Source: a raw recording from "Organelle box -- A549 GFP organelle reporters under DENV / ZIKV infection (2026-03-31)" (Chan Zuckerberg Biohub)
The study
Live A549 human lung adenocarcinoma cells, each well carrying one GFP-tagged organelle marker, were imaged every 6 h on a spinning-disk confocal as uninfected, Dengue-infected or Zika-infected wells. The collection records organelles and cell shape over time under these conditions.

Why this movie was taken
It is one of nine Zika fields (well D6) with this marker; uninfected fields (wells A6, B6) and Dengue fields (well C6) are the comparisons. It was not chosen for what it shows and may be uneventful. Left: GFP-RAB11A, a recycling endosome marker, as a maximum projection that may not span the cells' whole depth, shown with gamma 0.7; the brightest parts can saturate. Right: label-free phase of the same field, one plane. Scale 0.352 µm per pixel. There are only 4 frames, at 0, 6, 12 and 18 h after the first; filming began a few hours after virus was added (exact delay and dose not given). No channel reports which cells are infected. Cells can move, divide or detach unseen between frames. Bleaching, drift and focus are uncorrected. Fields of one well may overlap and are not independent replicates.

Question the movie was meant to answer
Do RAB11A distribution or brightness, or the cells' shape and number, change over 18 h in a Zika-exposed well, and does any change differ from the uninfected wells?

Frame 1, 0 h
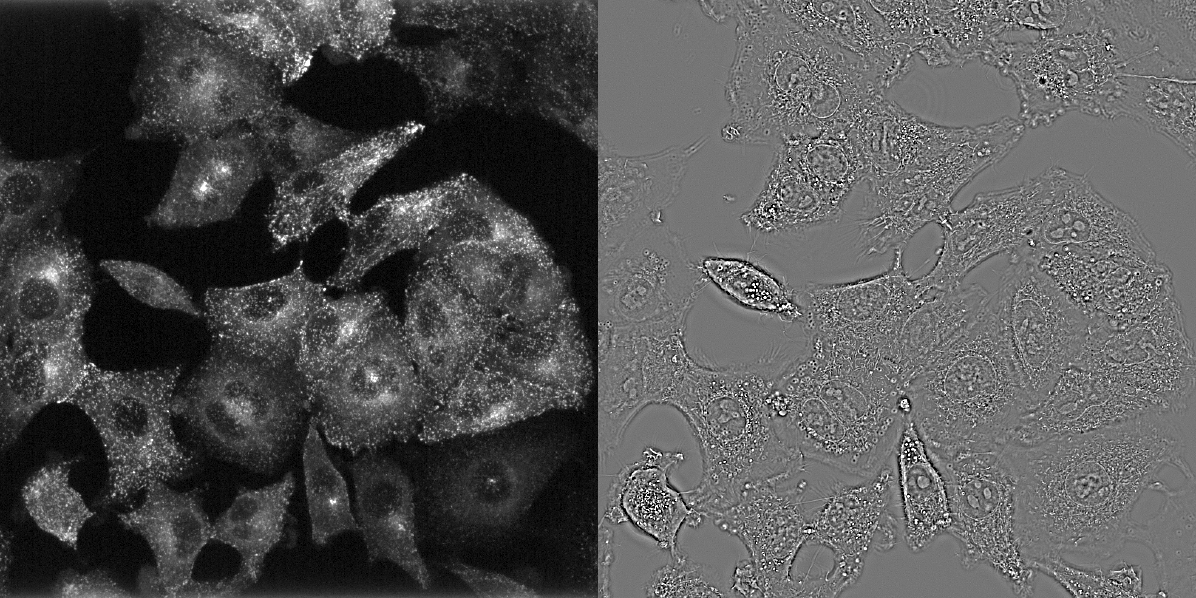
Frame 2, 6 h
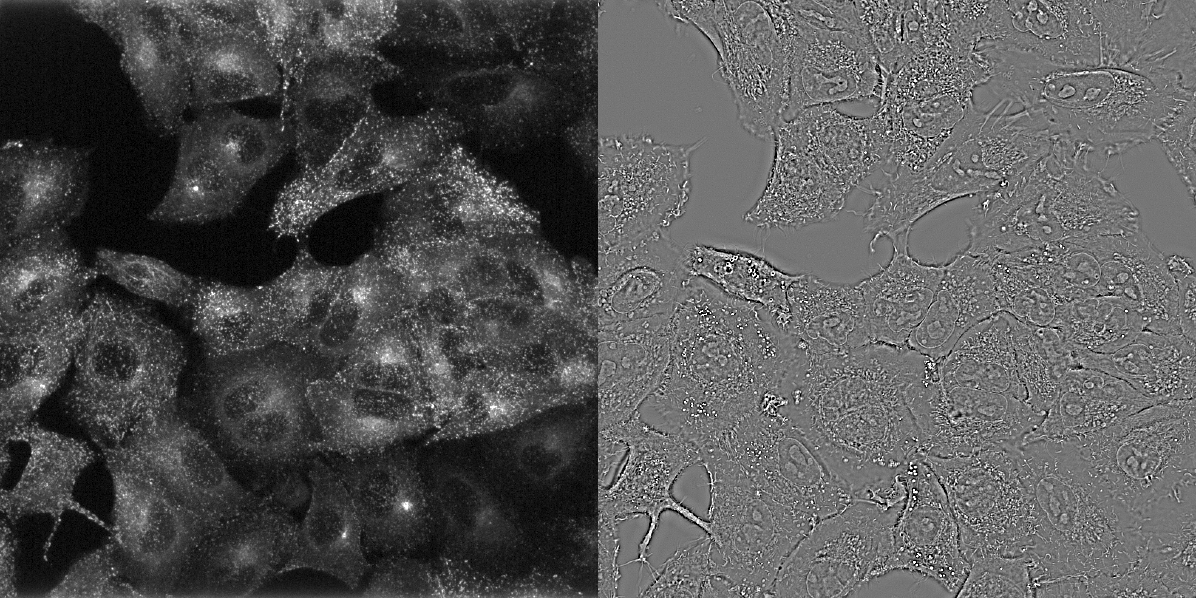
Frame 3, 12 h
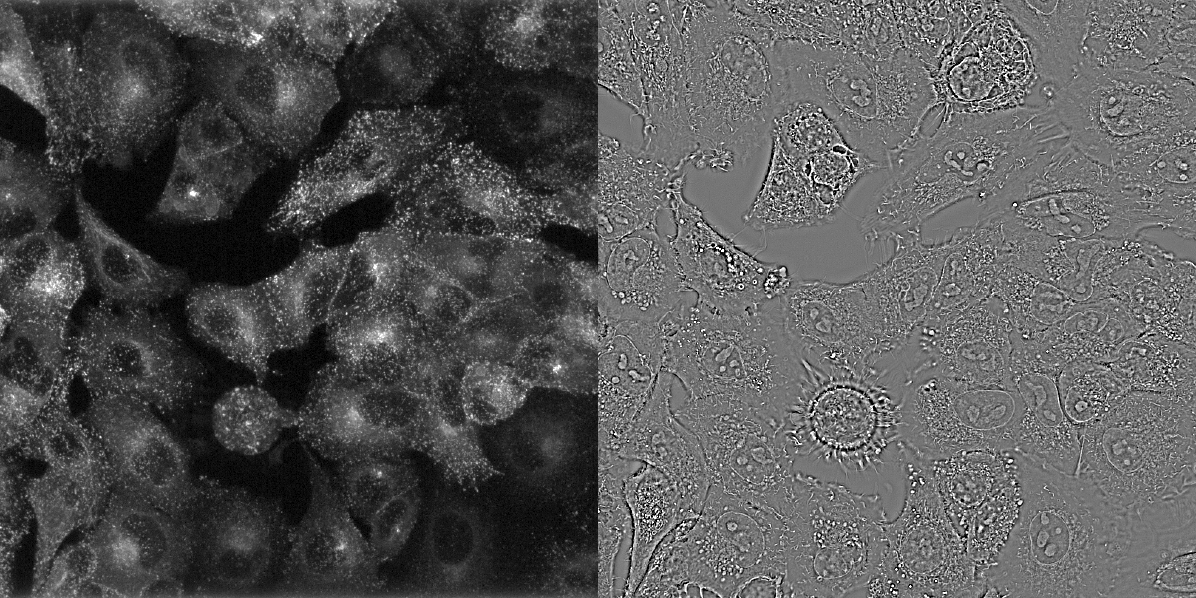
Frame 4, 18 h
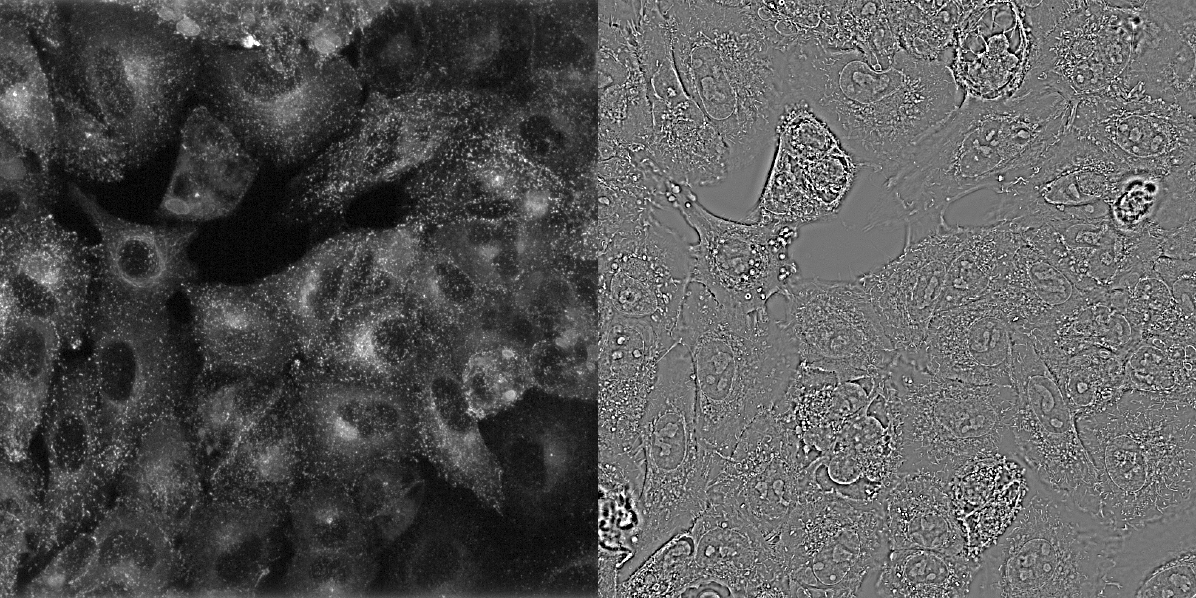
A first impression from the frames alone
Rounded inner mass within clear crescents: possible cell-in-cell (entosis-like) structures rather than viral vacuoles. In the frames, at 12 h both places show a thick cell in phase with a rounded inner mass bordered by clear crescents, and both persist at 18 h. The gap pair began with two nuclei and two RAB11A clusters. By 12 h it has one cluster and a straight RAB11A-lined contact; by 18 h the contact is gone and the remaining spot is smaller. Inference: one cell of the pair may have been taken into its neighbour, which would explain the lost cluster, the lost boundary and the crescents together. The notes considered only ER-derived vacuoles or breakup of the recycling compartment. Established knowledge: epithelial cancer cells can form cell-in-cell structures by entosis, and loss of matrix attachment or mitotic rounding can promote it. Vacuolation, overlap or fusion with a rounded-up cytoplasm remain possible.

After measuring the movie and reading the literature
Clear vacuoles in Zika well, probably not cell-in-cell
The rounded masses beside clear spaces in a few Zika-exposed cells look more like fluid vacuoles around the cell's own nucleus, an effect already described for Zika virus, than like one cell swallowed by another, but these images cannot settle it.

Whether a cell lies inside another cannot be tested here: there is no z-stack, DNA, membrane or ER marker, and no readout of infection. My attempt to look for a closed GFP rim failed its positive control.

What is seen is real. Two of two named places hold thick cells with rounded bodies beside sharp clear spaces at 12 and 18 h, and neither does at 0 or 6 h. Across movies, 8 of 12 Zika quadrants at 18 h contained such cells, against 0 of 12 Zika at 6 h, 0 of 16 uninfected and 0 of 8 Dengue, where one cell had small foam-like vacuoles instead. I had seen the fields before scoring, quadrants are not independent, and all Zika fields come from one well. An automatic patch count showed no such difference, though it did not isolate visible vacuoles. Most cells in the Zika fields looked unaffected.

In the top cell, several walled compartments indent a textured body with nucleolus-like inclusions. Entosis in culture is described as a round cell in one large vacuole with a crescent host nucleus. Vacuolation around the cell's own nucleus fits better, at about 75%; its ER origin and viral cause are inferred from published work.

The gap pair is unresolved. Two RAB11A clusters became one by 12 h and dimmed by 18 h; a narrow line appeared at 12 h, but a broader peak 5 px away at 18 h means it may have shifted rather than vanished. I count three rounded bodies by eye at 12 and 18 h against two nuclei at 0 h, where engulfment of one partner would leave two. Yet the right body is too bright in GFP at 12 h to be a clear nuclear shadow, which speaks against my reading. Division of the upper cell would explain the third body, line and lost cluster; an overlapping neighbour would too. One uninfected close pair lacked such a line, and total GFP fell by a third, unexplained.

The GFP maximum projection can superimpose cells and make or hide lines; the single phase plane can show a gap as a vacuole. Focus was not separately tested.

The record has no paper. The nearest paper opened, PMC7508361, reports strong vacuolation in Zika-infected myoblasts. Two searches found no flavivirus cell-in-cell report.

Verdict: structures confirmed; engulfment neither shown nor excluded, and less likely than a known Zika effect. The archive's 3D stacks could decide.

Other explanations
1. Cell-in-cell/entosis: about 8% top cell, 15% gap pair. For: rounded body with clear rim; cytoplasm-like GFP over the right body at 12 h; mitosis-driven entosis exists in adherent cells. Against: several pockets rather than one enclosing vacuole; three bodies where engulfment of one partner leaves two. A falling GFP sum does not exclude it.
2. A neighbour overlapping the pair (third body and line): about 40%. For: another nucleus lies just above at 0 h. Against: no GFP gain, though the sum can fall by other routes.
3. Extracellular gaps between thick or retracting cells: about 30% for gap-pair pockets, 10% top cell. For: pockets lie near borders and narrow. Against: walled sacs inside the top cell.
4. Fusion: under 5%; a faded line in a projection cannot show it.
5. Imaging artefact: under 5% for the clear spaces, which have sharp borders at two times. GFP is a maximum projection that can superimpose cells and hide or create lines and clusters; phase is one plane and can cut a vacuole or a gap alike. Six-hour spacing hides the transition.
Different features can have different causes, so these do not sum to 100.

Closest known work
Nearest opened: PMC7508361, Zika-infected human myoblasts with strong vacuolation and nuclear alterations, reminiscent of paraptosis. Same: large vacuoles after Zika exposure. Differs: myoblasts, 48 h, electron microscopy and known infection; here A549, one phase plane and no infection readout. Left as new: only an unproven example in A549 RAB11A cells.
- PMC6971992 (opened): review of Zika ER-derived vacuolation.
- PMC9555206 (opened): Zika vacuoles in neural progenitors.
- Monel et al. 2017, PMC5470047: not openable; known only through those papers.
- PMC13288479 (opened): Zika in A549, aggresomes; no match for vacuoles or Rab11.
- PMC5624876 (opened): entosis in A431/MCF7; round inner cell in one large vacuole, crescent host nucleus, 1.5-2% of cells.
- PMC5505699 (opened): mitosis-driven entosis in adherent cells.
- PMC8534218 (opened): cell-in-cell classification, including Epstein-Barr virus in-cell infection.
- PMC3310825 (opened): Rab11/FIP3 in furrow and midbody.
- PMC11496782 (opened): label-free phase imaging of virus-infected cells; no vacuole passage returned.
No flavivirus cell-in-cell paper appeared in two searches.

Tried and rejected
- GFP closed-rim test: failed its positive control (visible oval 0.08; random sites median 0.46, maximum 0.75; bodies 0.46-0.58). I therefore withdraw absence of a GFP outline as evidence against engulfment.
- Automatic clear-patch count: does not separate wells (main 74-103, uninfected 38-83, Dengue 49-106 per frame). It gives no support to the Zika difference, but it does not isolate visible vacuoles either.
- First shuffled sheet: flipping before cropping duplicated some tiles; redone in a check.
- Automatic nuclear diameters: 3.8-10.6 µm, threshold-dependent; not used.
- Daughter-pair comparison: one uninfected pair at two times, no straight GFP line; of the other three tiles, one was empty (my coordinate error), one held a single cell and one a Dengue pair without an evident line. Too few to decide.

